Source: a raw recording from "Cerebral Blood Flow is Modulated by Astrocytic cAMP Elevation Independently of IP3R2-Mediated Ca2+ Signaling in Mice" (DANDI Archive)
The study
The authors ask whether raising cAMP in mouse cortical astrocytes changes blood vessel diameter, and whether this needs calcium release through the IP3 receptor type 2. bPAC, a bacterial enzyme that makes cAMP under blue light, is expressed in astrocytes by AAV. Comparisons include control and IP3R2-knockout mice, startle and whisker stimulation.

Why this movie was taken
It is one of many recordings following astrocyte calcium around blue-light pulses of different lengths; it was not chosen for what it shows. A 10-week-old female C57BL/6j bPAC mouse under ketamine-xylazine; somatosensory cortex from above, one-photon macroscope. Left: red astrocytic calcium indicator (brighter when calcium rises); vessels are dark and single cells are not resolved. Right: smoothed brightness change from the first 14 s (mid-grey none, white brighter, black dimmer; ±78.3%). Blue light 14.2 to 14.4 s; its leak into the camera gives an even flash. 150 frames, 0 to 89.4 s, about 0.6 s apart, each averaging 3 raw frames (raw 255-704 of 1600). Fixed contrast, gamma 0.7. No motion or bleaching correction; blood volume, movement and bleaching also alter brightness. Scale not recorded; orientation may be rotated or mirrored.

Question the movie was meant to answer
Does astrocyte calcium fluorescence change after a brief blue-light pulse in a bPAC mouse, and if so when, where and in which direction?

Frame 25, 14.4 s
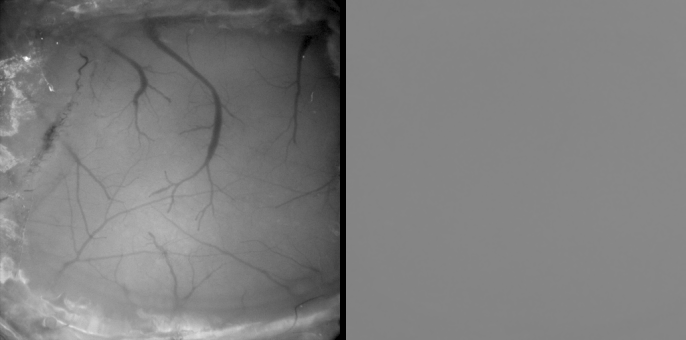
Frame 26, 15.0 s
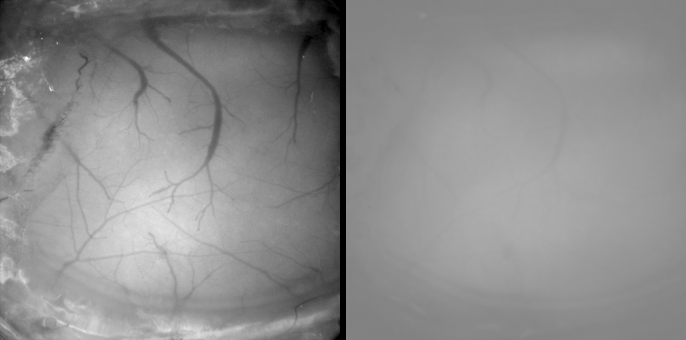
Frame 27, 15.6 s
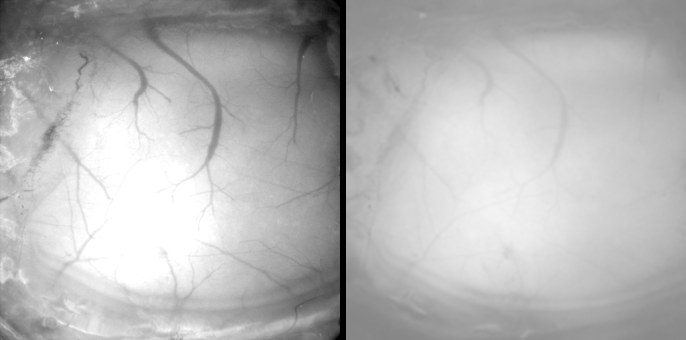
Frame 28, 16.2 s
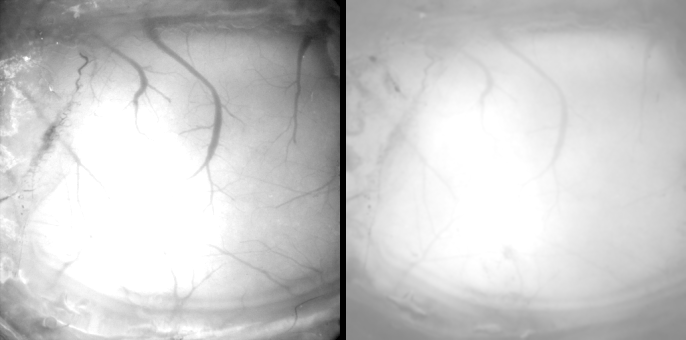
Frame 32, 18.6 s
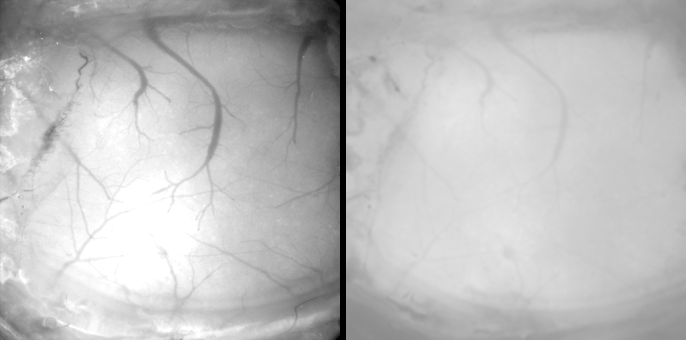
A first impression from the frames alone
Short delay and accelerating rise suggest a threshold in every region at once. Seen: 14.4 s shows mainly the flash, 15.0 s about a quarter above baseline in the centre, 15.6 s two-thirds or more, and 16.2 s beyond the display limit, all after the light has ended. Established: cAMP can sensitise IP3 receptors, and calcium helps open them. Inference: a route from cAMP to calcium this fast, under anaesthesia that suppresses noradrenergic drive, suggests that resting IP3 is already close to threshold or that a quicker Epac-phospholipase C route acts. Photoactivation of the indicator could contribute to the first step only.

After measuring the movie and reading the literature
Light-made cAMP raises astrocyte calcium within about a second
In 4 of 4 recordings from mice carrying a light-driven cAMP enzyme, and not in the 1 control recording, astrocyte calcium climbs within about a second of a blue flash, but the S-shaped rise cannot show whether a threshold was crossed.

Does the abrupt calcium rise after a 200 ms flash mean that astrocytes sit close to a threshold? The rise is real, but these data cannot tell. The tests that could decide (raw 5 Hz frames, an intensity series, blockers, IP3R2 knockouts) were not available, and single cells are not resolved.

Seen. Fluorescence rises after light-off in 4 of 4 bPAC movies and in 0 of 1 control. In an unclipped area of the main movie it goes 20.6, 49.6, 60.6, 62.6% and then falls. The tissue does not move, and the control is back at baseline one frame after its flash. Flash leak and indicator photoactivation therefore do not explain the main rise, with the caution of one control and an unnamed indicator.

The second step exceeds the first in 57 of 57 unclipped blocks, but the third exceeds the second in none. Each frame averages three raw frames, and a single-stage rise after a plain 0.67 s delay fits nearly as well as more complex chains. Averaging across a delay could thus produce the two-step acceleration in this movie. It cannot produce a simple rise from light onset, which fails (rms 5.19%). In rec_16130118 acceleration lasts three steps in 110 of 110 blocks, so real curvature exists there. Clipping removes the brightest centre, and light timing is uncertain by 0.2 s.

Regions start nearly together: the fitted delay is 0.32-0.44 s and independent of response size, while the rise is slower in weaker areas. This supports the first reader's 'at once'. Delays differ about twofold between mice. Timing follows a leak map in all three 200 ms movies, but also distance from the window centre, and a second leak estimate fails in one mouse (-0.04), so light dose is only one possible cause.

Against a plain linear cascade, shape changes with amplitude, whereas a linear chain would keep it fixed. Graded timing does not exclude a threshold, since faster cAMP rise would cross it sooner. Pulse length gives contradictory answers: 3 s produced a smaller peak than 200 ms in one pair, and 1 s a larger one in the other; recording order is unknown.

I favour a delayed multi-step cascade (about 55%) over a tissue-wide threshold (about 35%), while release thresholds within cells stay open. Resting IP3 and Epac are untested. The nearest paper opened is PMC4169180, where an optogenetic Gs receptor raised calcium in cultured astrocytes through adenylyl cyclase and phospholipase C, mostly by released ATP. What may be new is only the in vivo timing, and the source paper, which I could not read, may already show it.

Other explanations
1. Calcium threshold or regenerative IP3-receptor release: about 35%, overlapping with the main account at cell level. For: delay uniform within a mouse, nonlinearity, smaller response to 3 s light. Against: no shared time or size between mice; not needed for the shape. Resting IP3 'close to threshold' is untested.
2. Timing map set by local light dose. Half-rise is earlier where the control mouse's leak is higher (block Spearman -0.57, -0.50, -0.53), and maps correlate between mice (0.76-0.93). Against: the leak measured in the 3 s movie does not predict rec_16130118 (-0.04), and half-rise also follows distance from the centre (0.64, 0.85, 0.68), so optics or expression at the window edge explain it as well. About 40%.
3. Epac-phospholipase C or released ATP: precedent in culture; untested here.
4. Indicator photoactivation: known for R-GECO1; control at -0.4% in the next frame and peak 2-4 s after light; indicator unnamed, one control. <3% for the main rise.
5. Flash leak, carry-over, motion: <1%.
6. Blood volume: too large and fast, dilation should darken (established knowledge): <3%.
7. Neuronal or sensory response to the flash: none in the one control: <5%.

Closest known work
Nearest: PMC4169180 (passages opened): light-driven Gs receptor in cultured astrocytes raises calcium; blocked by adenylyl cyclase and PLC inhibitors, mostly via released ATP, Epac proposed. Same: light, cAMP route, astrocyte calcium. Differs: culture, receptor rather than bPAC. Left as new at most: the in vivo time course, which the unread source paper may already plot.
PMC8019746 (passages opened): opto-Gq in anaesthetised cortex, onset 5.71 s at 0.1 mW, 2.76 s at 1 mW. Same: cortex, brief blue light. Differs: Gq, single cells, +20% criterion, so not directly comparable.
PMC5471599 (passages opened): cAMP sensitises IP3 receptors but cannot open them alone; Epac can stimulate PLC-epsilon.
PMC3586699 (passages opened): R-GECO1 photoactivation, absent in RCaMP.
PMC6981284 (passages opened): noradrenaline-driven astrocyte calcium blocked by prazosin, not propranolol; it counts against a general cAMP-to-calcium route in vivo.
PMC10487464 (passages opened): opto-Gq calcium and vessels; no cAMP.
PMC12554215 (passages opened): DdPAC in cortical astrocytes; LTP and blood flow, LTP kept in IP3R2 knockouts.
PMC8522238 (one passage): PACmn in neurons. PMC4298566 (opened, no match): bPAC in sperm.

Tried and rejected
Flash leak and carry-over; motion with imposed-shift check (a check failed on a software argument and was rerun); rolling-shutter banding; clipping (clipped pixels excluded or unclipped ROIs used); single-stage rise from light onset (rms 4-5%). My own first argument, that graded timing refutes a threshold, was rejected after a check. My first reading of 'not all regions at once' was narrowed: the rise rate varies, the start delay hardly does. The longer-pulse argument for saturation was rejected because the second pair went the other way. Half-rise maps of the 1 s and 3 s movies were not used: flash overlaps the rise.

